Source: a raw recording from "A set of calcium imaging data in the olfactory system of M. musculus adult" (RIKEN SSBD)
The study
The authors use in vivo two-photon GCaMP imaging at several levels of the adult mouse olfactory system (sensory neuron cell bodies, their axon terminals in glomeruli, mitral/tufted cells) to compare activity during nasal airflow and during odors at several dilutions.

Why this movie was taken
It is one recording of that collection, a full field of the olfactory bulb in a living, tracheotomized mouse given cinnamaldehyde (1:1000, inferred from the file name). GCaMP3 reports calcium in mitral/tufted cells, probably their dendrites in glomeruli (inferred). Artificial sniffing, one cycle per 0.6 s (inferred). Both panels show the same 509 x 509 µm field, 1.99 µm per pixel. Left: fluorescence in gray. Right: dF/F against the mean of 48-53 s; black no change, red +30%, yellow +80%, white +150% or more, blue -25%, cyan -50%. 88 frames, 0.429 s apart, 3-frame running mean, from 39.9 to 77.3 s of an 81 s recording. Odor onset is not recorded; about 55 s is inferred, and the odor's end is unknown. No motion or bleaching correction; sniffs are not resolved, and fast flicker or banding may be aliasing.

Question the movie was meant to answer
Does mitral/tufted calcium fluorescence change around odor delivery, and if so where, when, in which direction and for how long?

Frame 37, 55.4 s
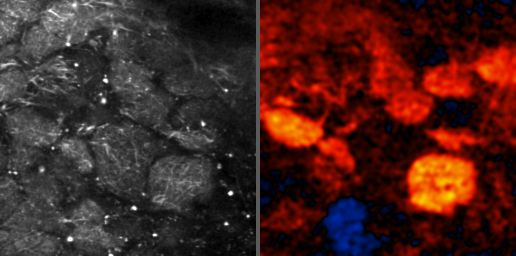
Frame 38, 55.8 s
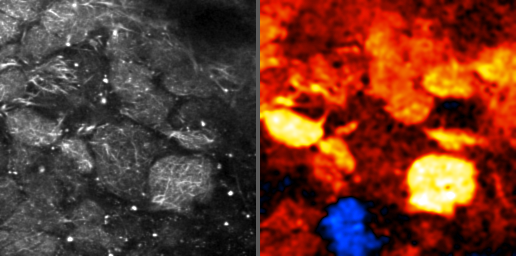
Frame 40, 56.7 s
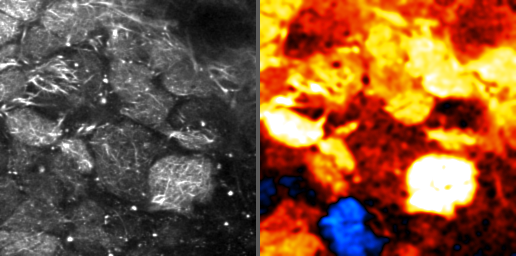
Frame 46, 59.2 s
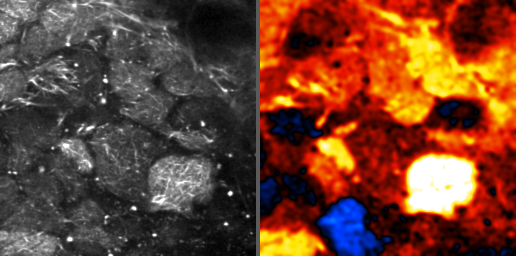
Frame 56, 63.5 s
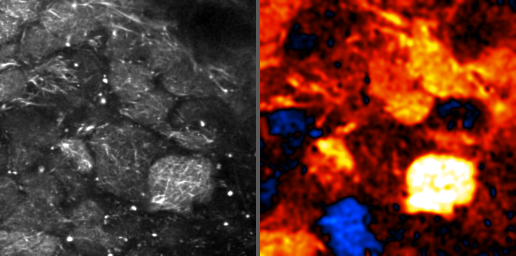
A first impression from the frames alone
One glomerulus fires, goes silent during presumed continuing odor, then turns on again and stays on. Seen: the whole outline lights at 55.4 s and peaks near 56.2 s. It is at or slightly below baseline from about 59 to 68 s, rises again from about 69 s to roughly +80%, and is still there at 77.3 s. Bordering dendrites stay active during the collapse, so loss of focus is unlikely. The summary says two other trials repeat this. Inference: a high-affinity glomerulus whose sensory neurons enter depolarization block at high concentration and resume firing as odor washes out would give this sequence. Feedback inhibition with release is the main alternative. The long plateau needs continuing drive, such as residual low-concentration odor, because airflow alone should only restore baseline.

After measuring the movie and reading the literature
One smell unit fires, falls silent, then rebounds
In 3 of 3 recordings of one mouse's smell centre, one ball of nerve endings answered cinnamaldehyde with a burst of about three seconds, went quiet while neighbours kept responding, and came back on for the last eight seconds filmed, after the odor seems to have ended; the same pattern has been published for other odors.

What cannot be tested comes first: these movies hold no sensory terminals, dilutions, air-only trials or odor trace, so the cause of the pattern is open. The pattern itself is firm. It was seen in 3 of 3 trials, but in one glomerulus of one field.

An oval of mitral/tufted dendrites lights at 55.4 s together with its neighbours, peaks near +1.3 dF/F (partly clipped by the color scale), and is at baseline by about 59.5 s. For the next eight seconds it stays at -0.03 to -0.05, while the square glomerulus stays at +0.94 and another stays suppressed at -0.22. Those two begin to change together near 67.4-67.8 s, which I infer is the odor's end. The oval turns on from 69.1 s and averages +0.55 to +0.58 over 73-77 s.

The trials have independent noise. None shows a whole-pixel shift, and the test recovers a deliberate one. The surround shows neither the quiet phase nor the plateau. The 3-frame mean and 0.43 s sampling smooth the edges but cannot make events lasting seconds; gray and color panels agree, so color coding did not create it. Puncta contrast does fall by 10-14% near 66-69 s, so the small dip below baseline may be partly dimming or axial movement.

The first reader's idea, depolarization block in the most sensitive sensory neurons with firing restored as odor clears, has a strong precedent. PMC11633753, which I opened, describes a burst, a fall below baseline and a delayed rebound in one mitral/tufted glomerulus at strong ethyl tiglate; the rapid adaptation is present in sensory terminals and survives GABA-B and D2 block. I put block at about 60%. Against it here, the oval does not lag its neighbours at onset as that paper found at high strength, and five of six further odors there did not show the effect.

Circuit inhibition with release is the main rival, at about 25%. The field contains inhibition, and a patch near the oval turns on only after odor in 3 of 3 trials. Release alone does not readily give a plateau well above a quiet baseline.

What remains new is small: one more odor, and a preparation in which a change in the animal's own breathing is not a likely cause. The source paper was not available, so its figure may already show this glomerulus. Imaging its sensory terminals across dilutions would decide: block predicts sustained terminals at weak odor and silent ones at strong odor.

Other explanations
1. Bulb-circuit inhibition (feedforward, lateral or cortical) silences the tufts, and release brings them back: about 25%. For: another glomerulus is suppressed to -0.22 through the odor in 3 of 3; an OFF-only patch near the oval (y 186, x 39, 586 px) shows -0.03 to 0.00 at 56-58 s, +0.21 to +0.24 at 69-71 s and +0.11 to +0.14 late, in 3 of 3, so post-odor activation here does not require a first burst. Against: release from inhibition alone would restore a quiet baseline, not hold +0.56; published pharmacology in a matching case points to the nose, though it tested presynaptic GABA-B and D2 only.
2. Other receptor-level causes (strong transduction adaptation, antagonism or an impurity, with residual odor): about 10%. Fits the traces; not testable.
3. Block within mitral/tufted cells, or post-odor persistent firing: about 4%. Block there might be expected to keep dendritic calcium high; it falls to baseline.
4. Focus, motion, bleaching, splicing or display: under 1% for the three-phase course. No lateral shift; gray and color agree; separate noise. The 10-14% loss of puncta contrast may contribute to the small negative values.
5. Brief or pulsed odor: about 1%. Neighbours respond until 67.4 s in 3 of 3.

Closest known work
PMC11633753 (Conway et al., Sci Adv 2024; opened): nearest. Same: mouse mitral/tufted glomerular calcium; at strong odor one sensitive glomerulus bursts, adapts to below baseline during 60 s of odor and rebounds after a delay (1.35 dF/F, delay grows with strength). Attributed to receptor neurons and depolarization block. Of six further odors, hexyl acetate gave adaptation below baseline and five did not in the dorsal field. Different: cinnamaldehyde (no match in a word search), GCaMP3, tracheotomy with inferred artificial sniffing, about 12 s of odor (inferred), return within about 1.5 s, no lag at onset. Left as new: one more odor and a breathing-independent preparation, in one glomerulus.
PMC8059884 (opened): glutamate input and mitral/tufted calcium are highly correlated, suppression included; no burst-silence-rebound in the passages read.
PMC11908152 (opened): non-monotonic concentration responses explained by inhibition; no rebound in the passages read.
PMC5890244 (opened): mitral/tufted responses in the first sniff only.
PMC6397952 (abstract only): cells selective for concentration decrements, OFF-like.
PMC4585128 (abstract opening only): habituation after 30 s odor; title attributes it to reduced peripheral input.
Tadres 2022 (PMC9757753): not in the open collection; known only through Conway's citation.

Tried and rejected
Lateral drift, duplicate trials and spill-in from the surround: rejected. Axial movement: not fully excluded, since puncta contrast falls up to 14%, but far too small. A second glomerulus with the same course: none at four filter settings. Onset lag predicted by Conway: looked for, not seen. My first report said registration was checked in only two trials; a check completes the third. A check failed on an import and was redone; one search was refused for quota.

